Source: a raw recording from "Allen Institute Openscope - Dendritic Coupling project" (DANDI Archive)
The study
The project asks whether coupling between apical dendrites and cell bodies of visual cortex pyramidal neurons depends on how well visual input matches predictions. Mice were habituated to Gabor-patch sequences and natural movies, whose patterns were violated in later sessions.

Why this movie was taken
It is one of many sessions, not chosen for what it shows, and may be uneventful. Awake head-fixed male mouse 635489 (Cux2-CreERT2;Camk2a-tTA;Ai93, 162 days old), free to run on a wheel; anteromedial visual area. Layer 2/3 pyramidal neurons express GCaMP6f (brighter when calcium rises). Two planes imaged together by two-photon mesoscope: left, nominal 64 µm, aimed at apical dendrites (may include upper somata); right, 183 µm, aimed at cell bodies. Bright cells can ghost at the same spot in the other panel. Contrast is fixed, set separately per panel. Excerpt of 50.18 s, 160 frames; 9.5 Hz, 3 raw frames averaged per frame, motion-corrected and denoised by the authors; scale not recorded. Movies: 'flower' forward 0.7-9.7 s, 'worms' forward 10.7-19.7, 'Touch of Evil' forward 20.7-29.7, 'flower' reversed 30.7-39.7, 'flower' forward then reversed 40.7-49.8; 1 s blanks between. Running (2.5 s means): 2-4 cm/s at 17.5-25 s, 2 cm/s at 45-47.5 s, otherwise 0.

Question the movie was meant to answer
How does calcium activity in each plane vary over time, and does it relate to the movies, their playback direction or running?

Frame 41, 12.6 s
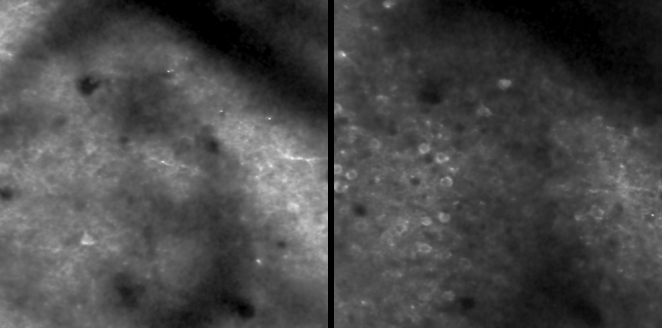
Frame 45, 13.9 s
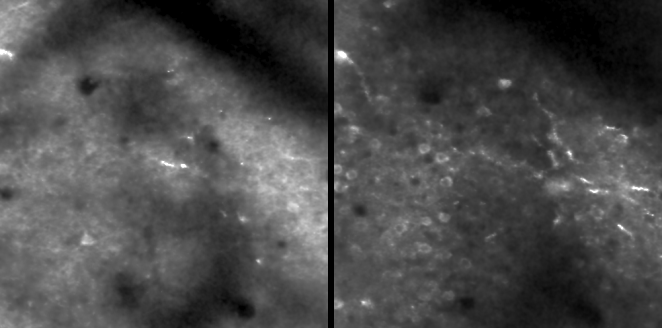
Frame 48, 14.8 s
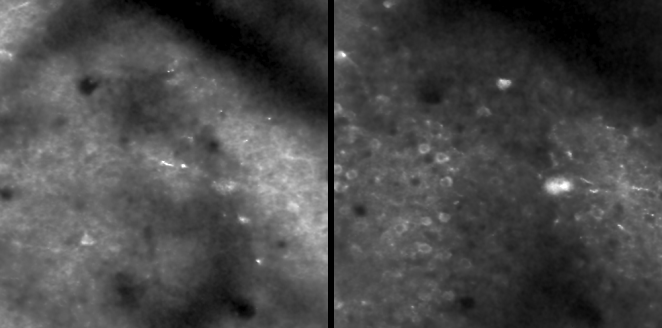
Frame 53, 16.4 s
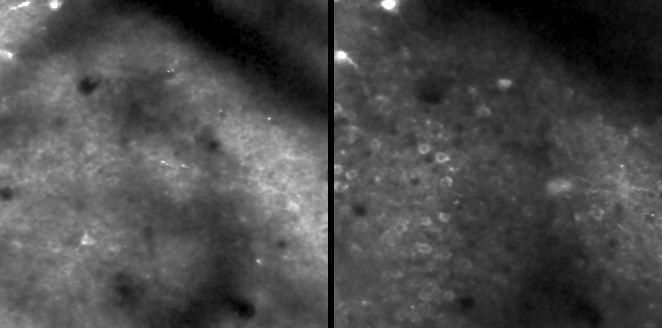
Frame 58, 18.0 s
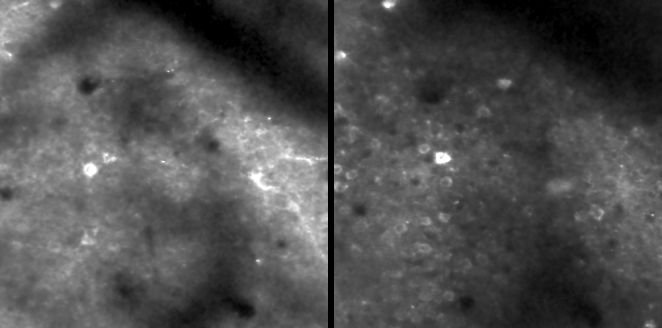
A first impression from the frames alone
One compact spot on the arbor's path lights alone at least twice, with the rest of the arbor dark. Seen: a single compact point lights at 9.8 s and again, at indistinguishable position, at 34.4 s. A small punctate cluster lights almost there at 41.3 s. In the joint bursts at 13.9-14.2 and 22.7 s, a beaded process of the arbor passes through this place. At the isolated flashes neither the arbor's other segments nor its blurred soma brighten. Known: back-propagating spikes load many branches together, whereas synaptic input can load a spine or short stretch. Inference: this may be a recurrent local input site on the same neuron, active with the mouse still and decoupled from the soma, which is the coupling the study asks about. A bouton or a dendrite of another cell crossing there is equally possible.

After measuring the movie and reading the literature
Lone flashing dot probably belongs to another cell
A tiny spot lying over a mouse neuron's branches flashed twice in 50 seconds while that neuron was silent, but its shape and a likely match two weeks earlier suggest, without proving, that another cell's fibre or edge crosses there.

The question is whether a small spot on a layer 2/3 neuron's branches lights by local input while its cell body is silent. The sighting holds for two isolated episodes at one site. The decisive tests of ownership, a z-stack or sparse labelling and full-rate raw traces, cannot be run here, so what follows on cause is inference.

Seen: the spot rises to 9 robust sd at 8.8-10.1 s and 6 sd at 34.2-34.5 s, centroids within about 0.6 px. The rest of the arbor changes by 4-6 units (null sd 4), against 219-253 in both joint bursts, the positive control. The cluster at 41 s is another source, 7-8 px away.

Does the spot belong to that neuron? Its core sits exactly on the ridge of the process, as the first reader said. Against ownership: in 2 of 2 main episodes the surround is brightest off the process, to the lower right (39 and 69 units), rather than along it (10 and 9 upward, 31 and 25 downward), whereas in both bursts it is strongest along the process. Also the core rises about 176 units alone but everything there rises only 186-239 in a burst, and its sharp shape is not recovered in bursts above other ridge positions; a spine in focus would be expected to load with each back-propagating burst (established knowledge). Lone-flash sites show no significant excess on the arbor, 2 of 16.

Fifteen days earlier, registration predicts the site at about (225,121); one flash appears at (225,120) with the arbor dark. Only 0.5% of locations match the spot's shape as well. This suggests a persistent structure, as does a static punctum.

Measurements against my reading: the downward spread in the first episode runs along the process; the wing is weak in its early sub-peak and in the day-147 flash, whose core-excluded correlation is only 0.50-0.58, with 7.7 units in the fixed wing box. The wing area also rises in bursts, one unrelated flash has a larger wing, day 160 shows nothing at the spot, and field-wide matching is not significant. Projection along depth, three-frame averaging and denoising could shape the core or wing, and a 50 s excerpt cannot give a rate.

I infer, at about 70%, another labelled structure crossing the path; a local event keeps about 20%. The claim covers this one site. I found no paper from the dataset. Kerlin and colleagues already report rare isolated spine and branch events and warn that crossing axons and boutons mimic them; Francioni and colleagues give the same warning. Nothing new remains beyond one example in AM, and a caution for coupling analyses in densely labelled tissue.

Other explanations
- Local synaptic, spine or short-branch event on the same neuron: about 20%. For: core on the ridge, soma dark, some downward spread in E1, recurrence. Against: strongest spread off the process in 2 of 2 episodes, no distinct core in 2 of 2 bursts, no enrichment. Not excluded.
- Edge of another cell's soma: included in the 70%; core-plus-crescent shape at E2, but no ring resolved.
- Whole arbor rising weakly: about 3%; arbor 1-6 units, null sd 4.1. A rise below about 3% of a burst would be missed.
- Crosstalk, motion, noise or denoising product: about 7%. Left panel dark at the spot in E2 and E3, position stable, two or more consecutive averaged frames each time. The authors' denoising could have sharpened the core or altered the faint wing; untestable without raw data.
- The 41 s cluster as the same site: rejected. It is 2.3 times stronger in burst 1 than burst 2 (second lobe 1.8), other segments 0.6-1.5.

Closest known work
- Nearest: PMC6821494 (Kerlin 2019, opened at passages): L2/3 and L5 dendrites, motor cortex. Events restricted to single spines or branches exist but are rare; crossing axons and boutons, unless excluded, appear as strongly independent dendrite or spine activity. Same: compact event, soma dark, same confound. Differs: dense high-resolution images of the dendrite. Left as new here: nothing beyond one example in AM.
- PMC6974354 (Francioni 2019, opened at passages): branch-specific transients under 3% in L5 V1 tufts; contamination by axons or dendrites of other labelled neurons may mimic local signals.
- PMC6664352 (review, passages): boutons show spike-driven transients; spine signals need shaft subtraction.
- PMC10860604 (passages): sister study, no same-cell coupling.
- PMC8815790 (not opened; abstract opening): false transients from neighbouring sources.

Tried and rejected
- Axial offset from widths: flash core 3.7-4.7 px, process 4.1-5.9 px at y=128-130; inconclusive.
- Enrichment of lone flashes on the arbor: not significant.
- Field-wide cross-session matching: not significant. The 0.003 local chance in a check was computed after seeing the match and counted only one site in the window; replaced by the template scan. That scan's zero for rec_15984188 includes an amplitude threshold, so a weak flash could be missed.
- Stimulus link: 'flower' forward at 8.1-9.4 s of the clip and reversed at 3.5-3.8 s do not map to the same movie frames; 2 episodes are too few. Mean running was 0 in both.
- Dataset paper: not found.

